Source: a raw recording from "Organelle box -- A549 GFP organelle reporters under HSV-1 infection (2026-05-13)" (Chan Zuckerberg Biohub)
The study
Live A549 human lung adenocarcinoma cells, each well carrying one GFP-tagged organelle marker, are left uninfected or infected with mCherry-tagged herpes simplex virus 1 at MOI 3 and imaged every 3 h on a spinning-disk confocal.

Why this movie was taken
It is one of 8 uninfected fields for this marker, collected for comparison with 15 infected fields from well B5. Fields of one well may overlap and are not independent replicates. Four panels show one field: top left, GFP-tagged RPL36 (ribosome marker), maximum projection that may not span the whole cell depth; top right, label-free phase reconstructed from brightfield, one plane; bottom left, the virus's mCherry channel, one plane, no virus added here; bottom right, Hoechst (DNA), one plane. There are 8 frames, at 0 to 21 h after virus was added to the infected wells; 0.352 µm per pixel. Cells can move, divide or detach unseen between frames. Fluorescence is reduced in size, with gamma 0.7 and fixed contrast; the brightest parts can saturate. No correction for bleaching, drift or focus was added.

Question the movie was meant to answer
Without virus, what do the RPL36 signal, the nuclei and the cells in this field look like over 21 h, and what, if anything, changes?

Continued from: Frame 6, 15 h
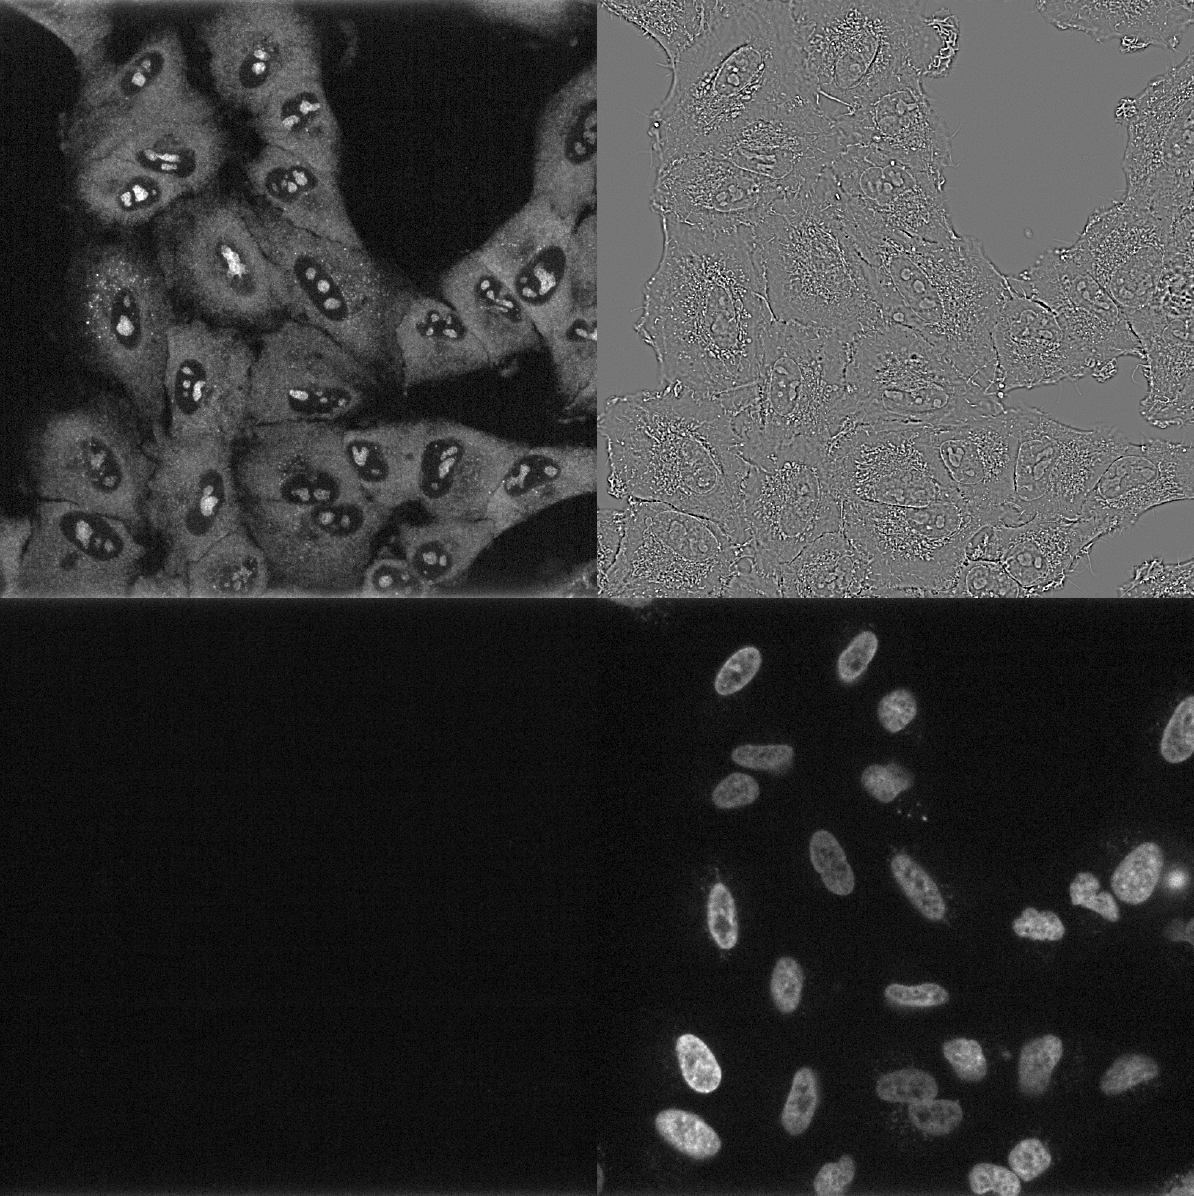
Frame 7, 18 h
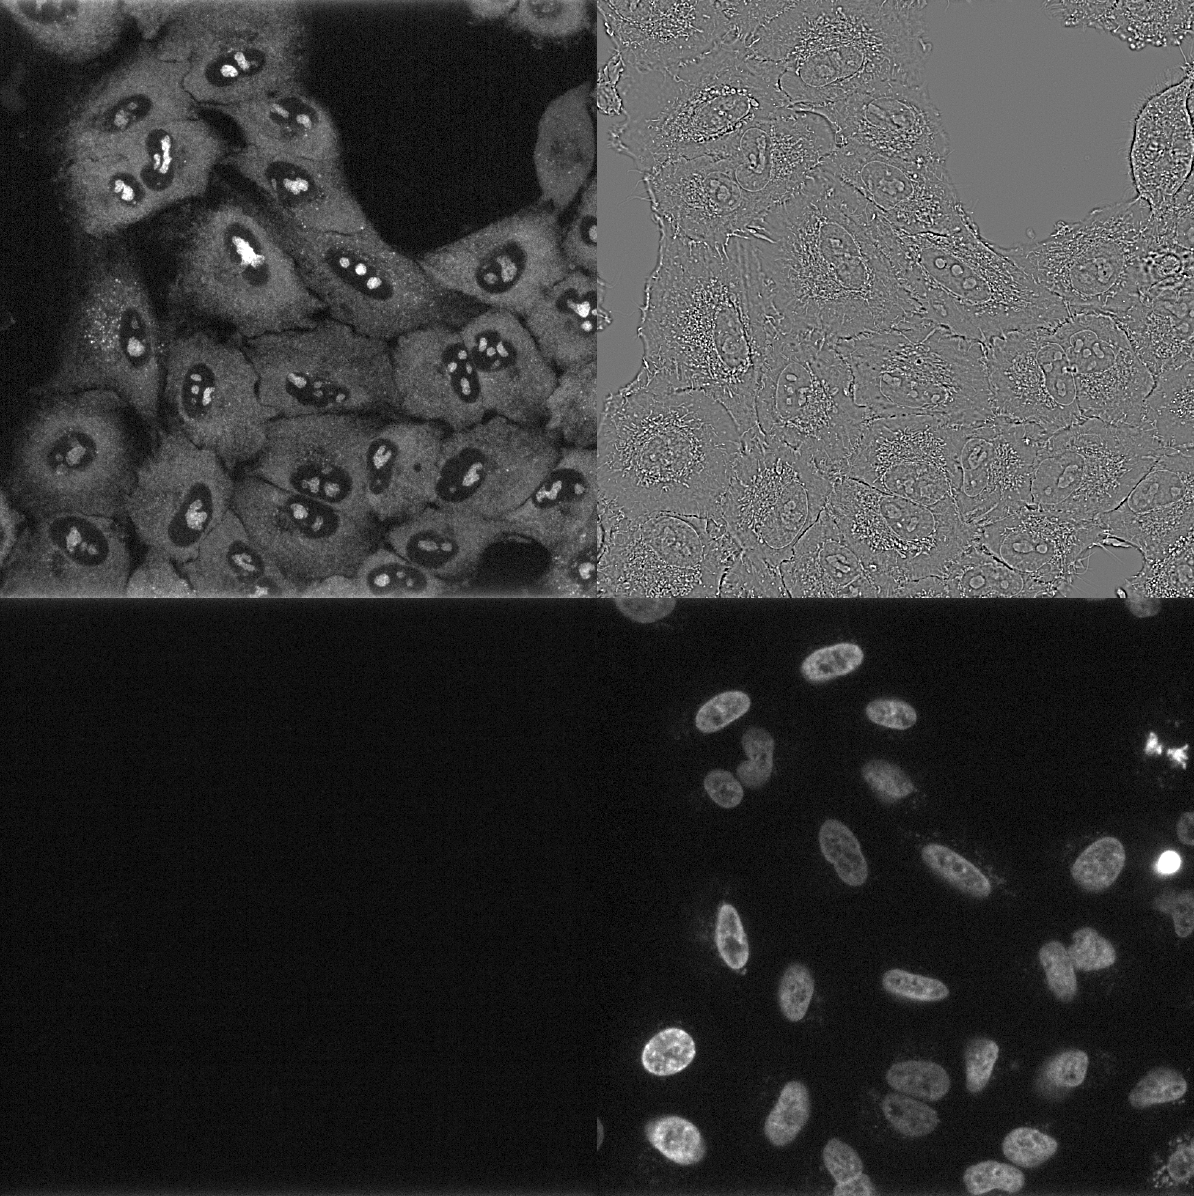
One cell is now caught in mitosis, the first clear case in this field. In the upper cell at the right edge, the interphase nucleus of 15 h has become two irregular, condensed DNA masses about 9 µm apart. RPL36 is diffuse, with no nucleoli and no sharp nuclear shadow, only a slight dip over the chromatin. That fits anaphase after nucleolar disassembly and envelope breakdown; the ragged chromatin could also mean a missegregating or multipolar division.

The compact DNA body below it is now a smooth, intensely bright sphere in a round, refractile body. Its persistence for 3 h favours a pyknotic, dying cell over mitosis, so occasional death probably occurs without virus.

The former upper bridge daughters, separated by a border at 15 h, have moved close together: their smoother nuclei touch, about 13 µm between centres, in what looks like one outline. A small refractile body where they meet could be a midbody remnant, and a seam runs part of the way below it. Tightly pressed or still-bridged sisters are therefore possible, as is regressed cytokinesis leaving a binucleate cell.

Spreading and migration have closed the enclosed gap and reduced the bare patch below the lower bridge to a small hole. Interphase nucleoli remain RPL36-rich; mCherry stays dark.

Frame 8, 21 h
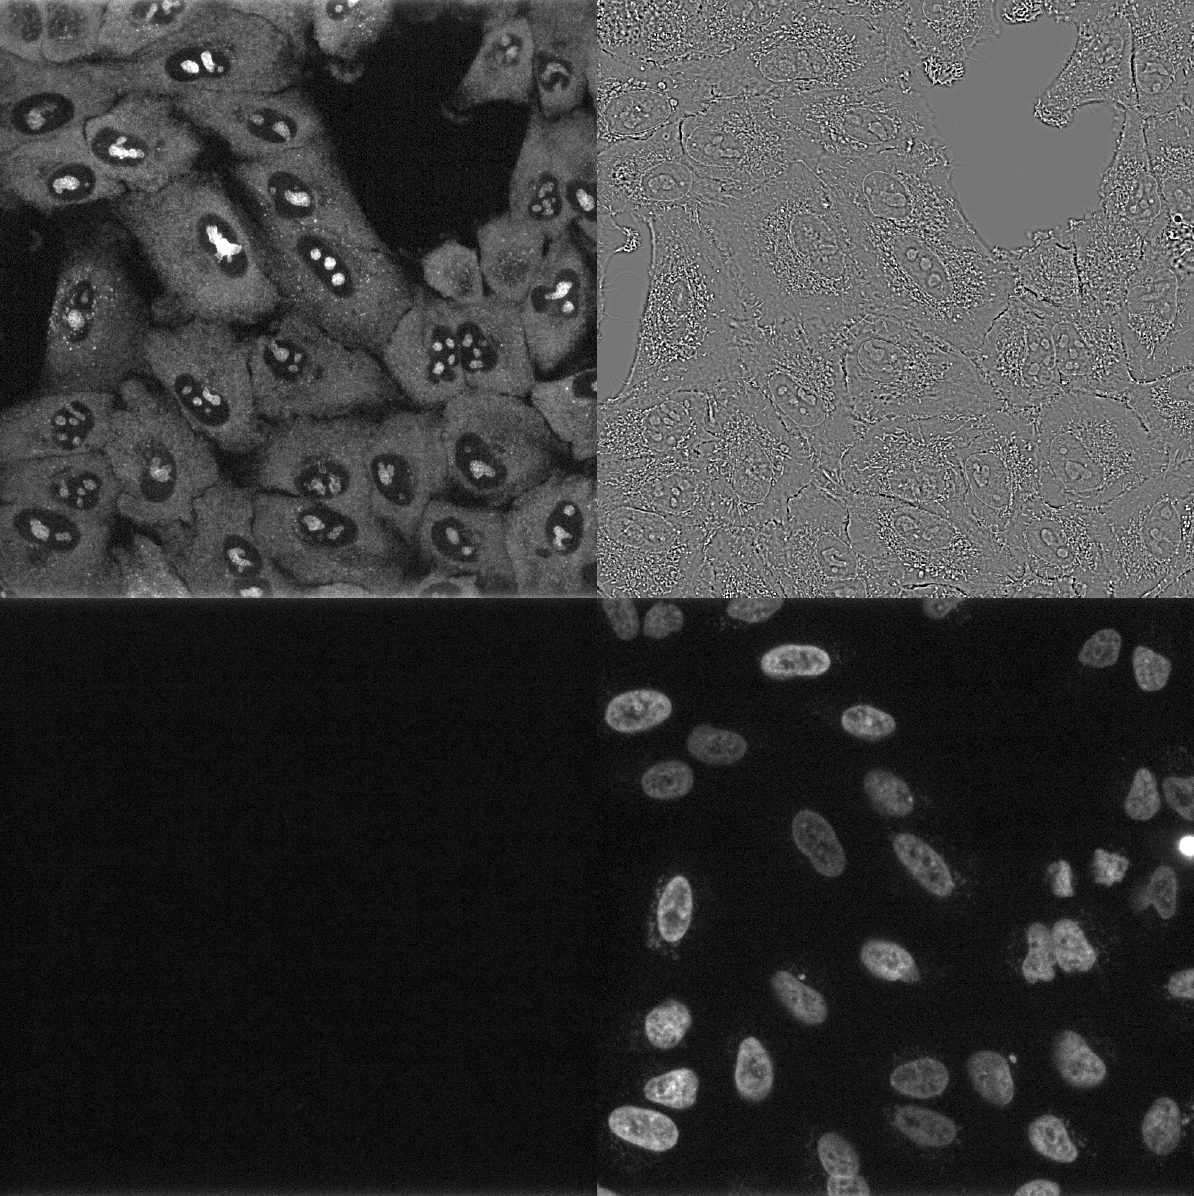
Proliferation continues to the end, and one division shows RPL36 before nucleoli have rebuilt. The cell beside the former upper bridge cell, interphase with bright nucleoli 3 h ago, has become two small, compact cells with ragged DNA masses about 17 µm apart. Their RPL36 is diffuse, but a faint nuclear shadow, shallower than in interphase, now covers the DNA. That fits telophase or very early G1, with the nucleus probably re-excluding cytoplasmic ribosomes before nucleoli return. The lower-left cell with coarse, bright DNA has also probably divided: two nuclei about 22 µm apart already contain several nucleoli. These are as dim as the mother's had been since 6 h, so weak nucleolar RPL36 looks like a lasting trait of that lineage, not a sign of approaching division.

The anaphase figure has gone, and nucleolated nuclei occupy its neighbourhood, so mitosis probably finished, but its daughters cannot be traced confidently. The bright DNA sphere persists at the edge, strengthening pyknosis. The two rejoined nuclei still lie about 12 µm apart; with the refractile body and a short seam still beneath them, a binucleate cell and pressed sisters remain unresolved.

Spreading and migration have closed the small lower hole and narrowed the upper bare area. Across 21 h without virus, interphase nucleoli remain RPL36-rich despite division, irregular nuclei and occasional probable death; mCherry stays dark.

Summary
RPL36, known to be imported into nuclei and built into pre-60S particles in nucleoli, stayed rich in interphase nucleoli, with a broad cytoplasmic pool, while this uninfected culture moved and grew. At 0–6 h one cell left its island behind a leading protrusion, its nucleus moving about 31 µm in 3 h, and joined a bridge to neighbours. Divisions were then inferred from paired nuclei: one by 9 h, another by 12 h, probably four more by 15 h. An anaphase-like figure at 18 h and a telophase or very early G1 pair at 21 h had diffuse RPL36 without nucleoli. Other new nuclei already held several nucleoli, fitting disassembly in mitosis and rebuilding afterwards. Nuclei in view rose from about 15 to nearly 40, through division plus cells entering the field. Cell cover rose from about 40% to 86% as spreading, migration and growth closed most of the bare substrate. One DNA body, blurred at 15 h and a bright sphere at 18–21 h, was probably a dying cell. mCherry stayed dark.

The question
The movie answers it clearly for appearance, partly for change. In every frame, interphase nuclei show RPL36-rich nucleoli in darker nucleoplasm. The brightest nucleolar signal fell by about a quarter from 0 to 3 h, then fluctuated without progressive loss, while single cells rose or fell about twofold. What changes is cell density, position, nucleolar brightness, shape and number, and brief nucleolar loss in mitosis (18 and 21 h). Notched nuclei, small DNA bodies and probable death occur without virus, so none alone should be read as infection. RPL36 around nuclei dimmed by about a third, and by about 20–30% in two other uninfected fields of this well, while the average over all cytoplasm barely changed; cell flattening, bleaching and real loss cannot be separated. In the one infected field compared, nucleolar and perinuclear RPL36 fell far more. Three-hour gaps hide most mitoses, steady RPL36 does not measure ribosome production, and one field cannot represent the culture.

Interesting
1. The upper bridge daughters had a border between them at 15 h, then came to lie with nuclei touching, 12–13 µm between centres, in what looks like one outline, still with many small nucleoli. A small refractile body and partial seam between them could mark a midbody and persisting border. Regressed cytokinesis and tightly pressed sisters are both possible. A membrane dye, midbody marker and z-stacks at 5–10 min intervals would test it.

2. The bilobed nucleus of 0 h, still notched at 12 h, gave way to three nuclei in a row at 15 h. Their summed Hoechst signal is about 1.5 times the mother's, against about 1.0–1.3 for other daughter pairs, which favours division plus an incoming cell over a tripolar mitosis; confidence is modest because Hoechst is one plane. Faster imaging with tubulin and centrosome markers would decide.

3. Nucleolar RPL36 differs widely between cells and does not simply announce division. It dimmed before division in the upper-left cell (6–9 h) and the upper lobed cell (12 h), but also fell by more than half by 9 h in the cell with three nucleoli in a row, which did not visibly divide. In the lower-left cell it was low throughout, and equally low in the daughters. Cell thickness, tag level or rRNA synthesis could differ. A FUCCI cell-cycle reporter, full z-stacks and rRNA labelling would separate these.

